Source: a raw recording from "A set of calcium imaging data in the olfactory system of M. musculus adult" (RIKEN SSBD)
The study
In vivo two-photon calcium imaging of olfactory sensory neurons, their axon terminals in bulb glomeruli, and mitral/tufted cells, comparing activity during nasal airflow and during odors at several dilutions.

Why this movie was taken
It is one trial of a concentration series (Mouse1, Area1) that also includes blank and guaiacol-mixture trials. A living, tracheotomized mouse receives artificial sniffing, one cycle per 0.6 s (inferred). GCaMP3 (brighter when calcium rises) is in mitral/tufted cells, probably their dendrites in glomeruli (inferred). The odor is a mixture containing acetophenone, 1:2700; name and dilution are inferred from the file label, proportions unknown. Both panels show the same 509 x 24 µm strip, 0.66 µm per pixel, enlarged 3x. Top: fluorescence in gray, lightly smoothed. Bottom: dF/F against the mean of 48-53 s, 4 µm blur: black no change, red +30%, yellow +80%, white +150% or more, blue -25%, cyan -50%. There are 207 frames, 0.106 s apart, each the mean of 3 scans, covering 48.0-69.8 s of a 73 s recording. Stimulus times are not recorded; onset at about 55 s is inferred from other sampled trials, and offset is unknown. No motion or bleaching correction.

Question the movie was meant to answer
Does mitral/tufted calcium along the strip change around odor delivery at this dilution and, if so, where, when and in which direction?

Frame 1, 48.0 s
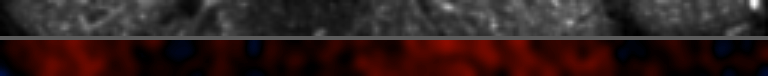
Mitral and tufted cells are the output neurons of the olfactory bulb. Each typically sends one apical dendrite into a single glomerulus, where it branches into a tuft and receives glutamate from sensory axons that share one odorant receptor. Periglomerular and short-axon cells shape that input and can suppress it, so an odor can raise calcium in some glomeruli and lower it in others. Sensory neurons can also respond to airflow itself: artificial sniffing or steady airflow has been reported to drive sensory axons in about half of glomeruli (PMC13116878). The trial asks what a dilute acetophenone-containing mixture adds to that activity.

GCaMP3 fills finely textured territories separated by darker gaps, probably dendritic tufts of neighboring glomeruli; the broad central territory, about 165 µm long, may hold more than one. About 7 s before the inferred odor onset, the strip is already slightly uneven: calcium signal in the left and central territories averages 7-9% above their own 48-53 s mean, while the right territory and the gaps stay near it. This fits ongoing, probably sniff-coupled activity shared among the dendrites of a glomerulus, but one frame cannot exclude slow drift or brain movement. The small patches below baseline are too weak to call inhibition.

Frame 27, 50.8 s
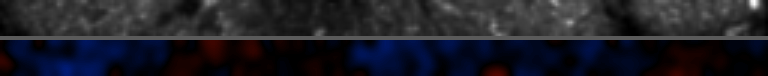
Before the inferred odor onset, mitral and tufted dendrites already rise and fall with every artificial sniff. Calcium crests in most territories near 48.5, 49.1, 49.7 and 50.3 s, about 0.6 s apart, with territory averages moving only about 3-6% either side of baseline. The left and central territories, 7-9% high at 48.0 s, are now 2-5% low, in one of the troughs. A trial without odor shows the same rhythm, so airflow alone is enough to produce it.

Near 49.7-49.8 s the dim stretch between the left and central territories, roughly 90 µm wide, rose together to about +12%, two to three times its neighbors, before fading by 50.0 s. Its sharp borders suggest one glomerulus whose tufts share input, so this stretch is probably a weakly labeled or quiet territory, not an empty gap.

The regular pacing argues against slow drift. Because the territories crest almost together, a small focus shift with each sniff could add to the rhythm. The lows are its troughs, not evidence of inhibition. An odor response must outlast or exceed these swings.

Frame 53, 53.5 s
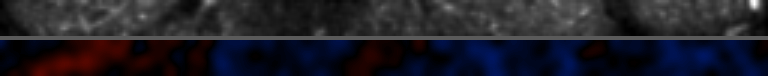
The mitral and tufted dendrites are still in their pre-odor regime: calcium keeps cresting about every 0.6 s with no lasting shift. After a shallow trough of 3-7% over most of the strip at 51.2 s, the left territory and the central one crest together near 52.1 s at about +4 to +7%, the dim stretch reaching a similar level about 0.1 s earlier, while the right territory stays 1-6% below its mean. A broad trough follows at 53.1 s. The left territory then crests at +9% near 53.4 s and is now about +4%, with its neighbors at or slightly below baseline.

Crest height therefore varies from sniff to sniff and from territory to territory, which argues against a uniform change in illumination or detection. Shared airflow-driven input, weighted differently by each glomerulus, probably explains this, although sniff-related focus shifts may contribute to the part that all territories share. The left crest lies within the earlier range, so it is not an odor response.

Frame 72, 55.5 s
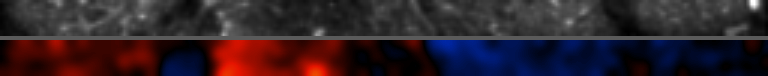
The tufts in the dim stretch have just taken in calcium abruptly, the first candidate odor response. They stood about 6-9% below baseline in the trough at 54.9 s, crested near baseline at 55.1 s and dropped again at 55.4 s, then jumped to about +15-22% by 55.5 s across their whole ~90 µm width. The jump falls where the next sniff crest was due, but it is already nearly twice this territory's largest earlier burst. A sharp onset shared by one territory suggests synchronous sensory input to a single glomerulus, and it fits the inferred odor onset. A strong sniff-driven event remains possible until it persists or repeats.

The left territory rises to about +9%, within its earlier range. In the central territory, the left ~60 µm crested at about +11% at 55.2 s, barely above its earlier sniff crests, and has faded, while the rest is about 7% low. The two parts meet at an oblique border, which suggests at least two glomeruli there. The small low beyond it is only marginally deeper than earlier troughs, so lateral inhibition is not shown.

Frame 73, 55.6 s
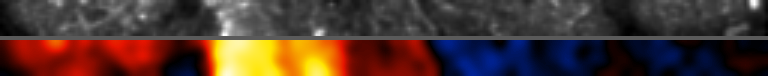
The tufts of the dim stretch are now strongly driven. In about 0.1 s their calcium climbs from roughly +10-30% to +50-120%, far above any pre-odor burst here, and raw fluorescence brightens too. The excess over earlier swings makes an odor response the likeliest reading, and the trial without odor shows no such rise in this territory. Persistence is still untested, and a low resting signal inflates the percentage.

The surge fills the same ~90 µm width and stops sharply at its borders, as expected if one receptor's sensory axons release glutamate onto all these tufts together. In bulb slices, external tufted cells excited by sensory axons add a strongly nonlinear excitation of mitral cells (PMC6709216) and may do so here. The flanks exceed the middle, perhaps because dendrites of different cells are recruited or labeled unequally.

The left territory reaches about +20%. In the trial without odor the same territory bursts to nearly +60% at this stage, so its rise is probably a response to the switch in airflow, not to odor. The left part of the central territory is at about +13%. The rest of it stays about 7% low without deepening as its neighbor surges, so lateral inhibition gains no support yet.

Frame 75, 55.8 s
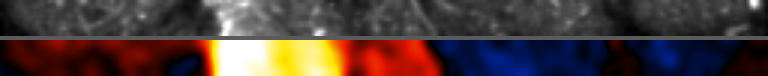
The tufts of the dim stretch take in more calcium, but the steep phase is ending. Their left half reaches about +150% or more by 55.7 s and the right half about +80-120%, with little further change at 55.8 s, although the display saturates at +150%. Activation is now clearly stronger on the left, probably because dendrites within this glomerulus differ in drive or labeling.

The left part of the central territory rises again, to roughly +25-35%, as far as its oblique border. Light spilling from the bright neighbor should fade with distance, so this is more likely its own weaker input. It comes about 0.5 s after its 55.2 s rise, close to the inferred sniff cycle, so sniff-paced drive is possible, but two rises cannot prove it.

The left territory meanwhile falls to about +10%, making its rise look transient. The rest of the central territory and much of the right one remain mildly low, still within earlier troughs, so suppression remains unproven.

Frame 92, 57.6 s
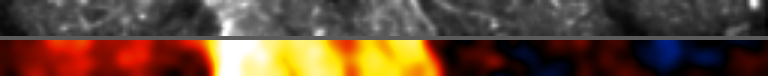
The mitral and tufted tufts now hold a sustained response, and a second glomerulus has joined. The dim stretch has stayed above about +80% for 2 s, with its left edge near or past +150%, so odor drive is now much likelier than a sniff-driven burst. Its calcium also ripples with each sniff: the right half crests near 56.2, 56.8 and 57.4 s.

The left part of the central territory climbs in sniff-sized steps, cresting at about +40% at 56.1 s, +75% at 56.4 s, +88% at 57.0 s and +95% at 57.5 s, with dips between. A less active seam separates it from the dim stretch and it still ends at the oblique border, so this is its own input, probably weaker and summed over several sniffs.

The left territory swings between baseline and +22%, cresting about 0.2-0.25 s after the dim stretch. Before the surge the two crested within about 0.1 s of each other, so odor delivery has delayed the left territory's sniff response. Glomerulus-specific latency fits this; a uniform focus shift does not.

The rest of the central territory returns to baseline or slightly above at 57.0 and 57.6 s, weakening the case for lateral inhibition.

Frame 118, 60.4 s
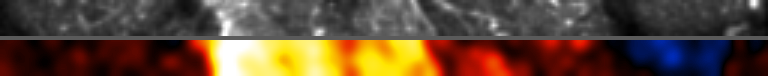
The mitral and tufted tufts of the two recruited glomeruli keep responding sniff by sniff about 5 s after the first surge, but the dim stretch is slowly weakening. Its right half crests at about +123% near 57.4 s and +96% now, while its troughs sink a little further each cycle. Receptor adaptation or presynaptic inhibition could cause this. The left part of the central territory cycles steadily between about +60% and +90%. Calcium falls quickly between crests, so input renewed at each sniff must sustain the response.

The right territory now looks genuinely suppressed. Its core averages 5-9% low, below any whole-cycle mean before odor, and its sniff rhythm shrinks from about 4% to under 2%. The rhythm stays strong there without odor, and neither bleaching nor focus drift should remove it so selectively. In other bulb recordings, suppressed output usually accompanied reduced glutamate input (PMC8059884), so lost airflow drive is a plausible cause.

The rest of the central territory is being recruited late: each sniff crest is generally higher, from about +6% at 57.5 s to +15% now. The left territory keeps cycling between about +6% and +27%, lagging the dim stretch.

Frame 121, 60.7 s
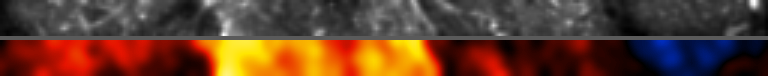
The mitral and tufted tufts of the two recruited glomeruli pass through another trough between sniffs, the deepest so far. In the dim stretch, the left half falls from about +130% to +77% and the right half from +96% to +57%. Lows have come every 0.6 s through this response, and the left half's have sunk from about +106% at 58.9 s to +93% at 60.2 s, so the interval fits the cycle while the growing depth suggests that input is weakening or calcium is being cleared faster. The left part of the central territory lags by about 0.1 s, holding until 60.6 s before slipping to +65%.

The left territory rises instead, from about +6% to +22%. This is its usual crest, about 0.24 s behind the dim stretch, and it argues against a uniform focus shift.

The rest of the central territory crests at about +21% at 60.5 s, its highest yet, and falls back to +10%. Its recruitment therefore still grows sniff by sniff, and this fall is a trough. The right territory stays about 8-9% low with little rhythm through both opposite changes, consistent with lasting suppression.

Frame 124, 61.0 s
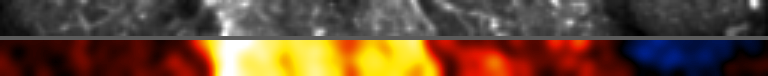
The mitral and tufted tufts of the two recruited glomeruli refill with calcium, as they have at each sniff. In the dim stretch, the left half climbs from about +77% at 60.7 s to +122% by 60.9 s, with its left edge again near +150%, and the right half from +57% to +94%. Such a quick rebound implies renewed glutamate release from still-active sensory axons.

Recovery is staggered. The left part of the central territory still sags to about +54% at 60.8 s, then returns to +84%; the rest of it dips to +6% and rises to about +21% by 61.0 s. These lags of about 0.1 s have held from cycle to cycle, so they are properties of each glomerulus. Weaker input probably takes longer to recruit dendrites. In other work, mitral and tufted cells likewise differ in inhalation-linked latency, beyond what their sensory input explains (PMC6597857).

The left territory falls from about +22% to +7%, the trough of its own later cycle. The right territory stays 7-9% low throughout, so its probable suppression does not follow this cycle.

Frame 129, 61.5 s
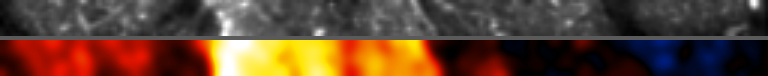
The mitral and tufted tufts of the dim stretch pass through another trough and refill, so their input is still renewed at each sniff. In the left half calcium ebbs from +124% at 61.0 s to a low of about +74% at 61.3 s, then recovers to +121% by 61.5 s; the right half moves from +94% to +53% and back to +83%. This low comes about 0.6 s after the one at 60.7 s, matching the inferred cycle.

The left part of the central territory sinks from +84% to about +56% and has only begun to turn, as expected from its usual lag. The rest crests at +23% at 61.1 s, then falls to about +4%, near its recent troughs.

The left territory has left its cycle. It rises to +17% on schedule at 61.2 s but, instead of falling, holds and then climbs to +22% by 61.5 s, where a trough was due. In the trial without odor this territory fires a second burst at about this stage, so the rise may mark a switch in airflow. The right territory remains 5-8% low without following the cycle.

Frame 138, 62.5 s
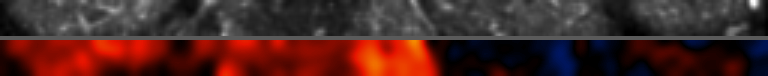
The mitral and tufted tufts of the dim stretch are losing their odor drive. Calcium in the left half falls from +121% at 61.6 s to +65% at 62.0 s and +18% at 62.5 s. Earlier troughs were shallower and refilled within about 0.2-0.3 s, so the refill due near 62.2 s is missing.

The left territory bursts to about +50% at 61.8 s, above its earlier swings, then falls to +20%. Its two bursts, at 55.6 and 61.8 s, are about 6 s apart, as in the trial without odor, so they probably mark the airflow switching on and off. Odor delivery therefore probably ended near 61.5 s.

The right territory, low throughout the response, climbs to about +16% at 62.2 s, then fades. Return exactly as the main response collapses argues against bleaching and fits release from suppression. It also shows that airflow had not stopped when the dim stretch missed its refill.

The left part of the central territory dips to +23% at 62.0 s, then creeps up to +38% without a sniff-sized swing. It now exceeds the dim stretch, supporting a separate glomerulus. The rest loses its late recruitment, returning to baseline.

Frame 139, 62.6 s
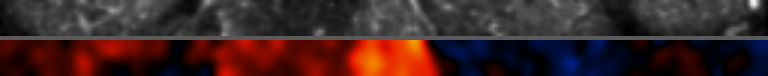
The mitral and tufted tufts of the left territory lose calcium quickly as their late burst dies away, from about +20% to +10% in 0.1 s. A similar burst decays just as fast in the trial without odor, so it probably reflects the airflow switch and needs no odor to explain it.

The dim stretch stays low, at about +10-20%, with no refill. Well over a sniff cycle has now passed since its last crest near 61.6 s, which strengthens the case that its odor drive has ended or greatly weakened.

The left part of the central territory holds at about +35-50%, still sharply bounded, so its dendrites remain active while the dim stretch is quiet. Lingering input or slow calcium clearance could explain that; no sniff-sized swing has appeared to favor continued phasic input. Beyond the oblique border, its neighbor sits about 4% below baseline, within earlier sniff troughs, and the right territory's rise has nearly gone. Neither shows inhibition now, and the right territory's possible rebound may be transient.

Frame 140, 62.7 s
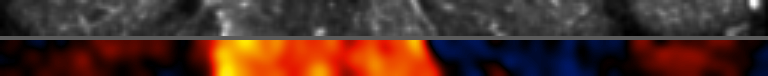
The mitral and tufted tufts of the dim stretch have just been driven again. In about 0.1 s their calcium jumps from roughly +10-20% to about +59% in the left half and +40% in the right, and about +70% along the left edge, with raw fluorescence brightening too. The jump fills the whole territory at once, so sensory axons probably released glutamate synchronously onto one glomerulus. It comes about 1.2 s after the 61.5 s refill, two inferred cycles, as if one sniff's renewal failed and the next succeeded. Because the left territory's burst suggests that odor flow stopped near 61.5 s, this is probably a response to lingering odor or a post-odor burst. It exceeds the largest pre-odor burst of about +12% several times over. Whether it repeats will help decide.

The right territory rises again, to about +12%, half a second after its 62.2 s peak. Its sniff rhythm, nearly absent during the odor period, is therefore returning, as expected if suppression has been lifted. The left part of the central territory stays near +45% with no matching jump, which supports separate input. Its neighbor beyond the oblique border stays about 4% low and the left territory slips to +6%, so a uniform focus shift is unlikely.

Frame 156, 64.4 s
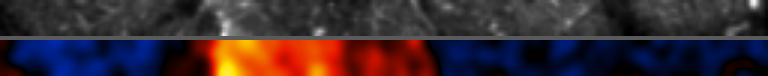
The mitral and tufted tufts of the dim stretch are being driven repeatedly again, so the jump at 62.7 s was not an isolated burst. Calcium in the left half crests at about +90-100% near 62.9, 63.4 and 64.0-64.1 s, and ebbs to about +55% near 63.2, 63.8 and 64.4 s. This spacing matches the sniff cycle, so sensory axons probably still release glutamate at each sniff. Odor trapped in the nose is one source; prolonged after-activity of the sensory neurons is another. The crests are lower than during odor delivery, and the left territory's burst at 61.8 s still places offset before the pause.

The left part of the central territory does not resume cycling. It drifts smoothly from +45% to +31% by 64.0 s, then to about +16%, with a sniff ripple of only 2-3% where it had swung by about 15%. This looks like a slow after-signal outlasting phasic input.

The right territory shows sniff crests of about +13 to +16% at 62.8 and 63.4 s and then settles near baseline, a brief rebound. The left territory sinks to about 9% below baseline; the trial without odor reaches similar lows, so odor suppression is not needed.

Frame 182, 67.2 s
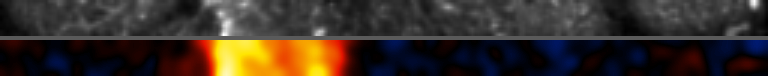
The mitral and tufted tufts of the dim stretch are now the only ones still strongly driven, about 12 s after the first surge. In the left half, calcium crests at about +95-103% near 64.7, 65.2, 65.8, 66.4 and 67.0 s, with lows of about +55% between, including 66.2 and 66.7 s; at 67.2 s it is already falling. These crests come every 0.6 s, so sensory axons probably still release glutamate at each sniff. Lingering odor or prolonged after-activity could explain this.

The left part of the central territory loses its response: from about +20% at 64.6 s to +10% at 65.0-65.5 s, baseline by 65.7 s, then about 2-9% below. Its tufts fade smoothly while their neighbor keeps cycling, which again supports separate input.

The left territory stays about 4-12% low for over 2 s, lowest at 65.0 and 66.2 s, returning to baseline only at the sniff crest of 67.2 s. The trial without odor shows the same low mean and the same depth at this stage, so drift or reduced airflow drive explains it without odor suppression. The shared dimming at 66.2 s is one sniff trough among many.

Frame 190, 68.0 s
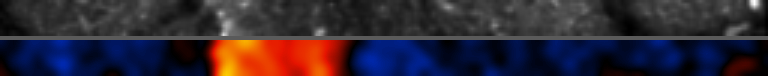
The mitral and tufted tufts of the dim stretch complete another sniff cycle and enter the next. The left half falls from +81% at 67.2 s to +50% at 67.4 s, crests at about +90% near 67.6 s, and falls again to +47% at 68.0 s, with the right half following at lower amplitude. The two lows are nearly equal and 0.6 s apart, so the present one is an ordinary trough. Sensory input probably still arrives at each sniff.

The left part of the central territory, once recruited, now sinks below baseline as a unit, from about 3% low at 67.2 s to 12% low, while tissue beyond its oblique border is about 5% low. This is slightly deeper than its pre-odor troughs and could be a post-response undershoot from periglomerular feedback, adapted sensory axons or lost airflow drive. However, this territory reaches similar lows late in the trial without odor, so shared drift may account for most of it.

The left territory was at baseline at 67.2 s, fell to about 8% low, nearly recovered at 67.8 s and is again about 7% low. That is its small sniff rhythm around a slightly lowered mean.

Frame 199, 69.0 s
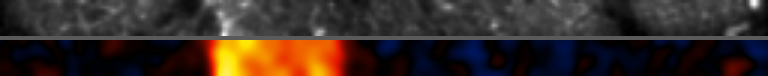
The mitral and tufted tufts of the dim stretch refill twice more, so the low at 68.0 s was again a trough and not the end of the response. In the left half calcium recovers to about +83% at 68.2 s, falls to +41% at 68.5 s, then climbs to +78% at 68.8 s, with the right half following at about +59%, +32% and +54%. Lows about 0.6 s apart fit glutamate release renewed at each sniff, some 13 s after the first surge. The crests are lower than the +95-100% seen near 65-67 s, so this late drive is slowly fading. Lingering odor or prolonged after-activity both remain possible.

The left part of the central territory is deepest at 68.1 s, about 14% low, then touches its mean at 69.0 s, with another dip to 10% low between. It too is cycling with the sniff, around a mean still several percent low, so a single crest at baseline does not end its possible undershoot.

The left territory touches baseline at 68.3 and 69.0 s with a dip of about 8% between, cresting about 0.1 s after the dim stretch. This is close to its lag before the odor, so the longer delay seen during the response has gone.

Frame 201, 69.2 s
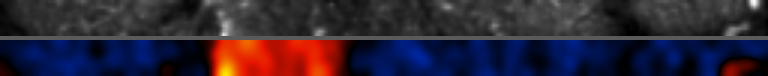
The mitral and tufted tufts of the dim stretch enter another sniff trough. Calcium in the left half falls from about +66% at 69.0 s to +37% at 69.2 s, and in the right half from +48% to +28%, with the left edge still highest. This low follows the one at 68.5-68.6 s by about 0.6 s, so it fits GCaMP3 decay between sniff-renewed inputs, and the territory is clearly active almost 14 s after the first surge.

The left, central and right territories dim with it, from near baseline to about 6-9% low. This is not unusual: outside the odor period all territories cycle almost together, within about 0.1 s, as they did before the surge. A shared pause in airflow-driven input between sniffs explains it, and a small focus shift with each sniff may add a few percent. Such a shift should change every territory by a similar fraction, so it cannot by itself produce the much larger fall in the dim stretch. The widespread lows are close to pre-odor trough depth and do not show inhibition.

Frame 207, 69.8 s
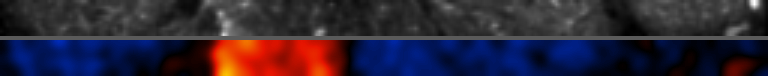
The mitral and tufted tufts of the dim stretch complete one more sniff cycle. Calcium in the left half climbs from +37% at 69.2 s to +78% at 69.4 s, with the right half at +57%, then both fall back by 69.8 s. The left part of the central territory moves only between about 7% and 11% low, so a shared focus shift cannot explain the rise. Sensory axons probably still release glutamate at each sniff, about 14 s after the first surge. The left territory crests near baseline at 69.5 s, about 0.1 s later, as it did before the odor.

The trial thus shows one strong response that paused near 62.5 s and resumed more weakly; one moderate response next to it that lost its sniff rhythm near 62 s and faded by about 66 s; slight late recruitment in the rest of the central territory; and probable suppression of the right territory, which lost its airflow rhythm during the response and regained it near 62 s. The trial without odor shows neither the large rises nor the rhythm loss, so the odor is the likeliest cause. Whether lingering odor or sensory after-activity sustains the strong glomerulus remains unresolved.

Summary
Mitral and tufted cells extend apical dendritic tufts into glomeruli, where sensory axons sharing one odorant receptor release glutamate, and local interneurons shape that input. GCaMP3 reported the resulting calcium. From 48 to 55 s, all territories cycled together every 0.6 s by about 3-6%, with occasional bursts to +12%; a trial without odor shows the same rhythm, so airflow probably drives it. From 55.5 s, one quiet, roughly 90 µm territory surged as a unit to +80% to +150% or more. The adjoining part of the central territory climbed in sniff-sized steps to +88-95% by 57.0-57.5 s. Both kept cycling every 0.6 s, while the strong one weakened gradually. The rest of the central territory was recruited late, cresting at +23% at 61.1 s. The right territory sat about 5-9% low and nearly lost its sniff rhythm. Near 61.5-62.5 s the state changed: the left territory burst to +50%, the strong territory collapsed to about +15% and skipped a refill, and the right territory rebounded to +16% with its rhythm restored. The strong territory then resumed cycling at lower amplitude to 69.8 s; its neighbor decayed smoothly to baseline by about 66 s.

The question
Largely answered for this trial. Calcium rises strongly in the dim stretch from 55.5 s and in the adjoining part of the central territory from about 55.7 s, and weakly and late in the rest of it from about 57.5 s. In the trial without odor the first two reach only about +8% and +12% at the same stage, and the third does not rise, so odor is the likeliest cause; a 1:8100 trial reproduces the first two. The right territory decreases slightly, with loss of its airflow rhythm, from about 56 to 61.5 s. This also appears at 1:8100 but not without odor, so suppression is probable although small. The left territory's bursts at 55.6 and 61.8 s also occur without odor, about 6 s apart, so they probably mark the airflow switch and place odor delivery at about 55.4-61.5 s. Its later low of 5-10% is also seen without odor. Stimulus times were not recorded, each condition was checked in one trial, and small focus shifts cannot be excluded.

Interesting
1. The strong glomerulus skips one sniff near 62.2 s, although the right territory shows that airflow continued, then cycles for 7 s more. This after-response averages about +80% here at 64-66.5 s, +32% at 1:8100 and near or below baseline without odor. Lingering odor or sensory after-activity could sustain it; the cause of the pause is uncertain. Measure odor with a photoionization detector and image sensory terminals.

2. The right territory loses its airflow rhythm while odor is present and rebounds when it ends. In other recordings, suppressed mitral/tufted calcium usually came with reduced glutamate input (PMC8059884), so block of the sensory neurons' airflow response or presynaptic inhibition is plausible. I am fairly confident of the change, not of its mechanism. Image glutamate there, and block GABA receptors.

3. Odor changes sniff timing. The left territory crests within 0.1 s of the strong one before and after odor but about 0.24 s later during it, a steady offset. Weak odor input arriving late in the sniff, or early inhibition, could shift it. Align repeated trials to the sniff, with terminal imaging.

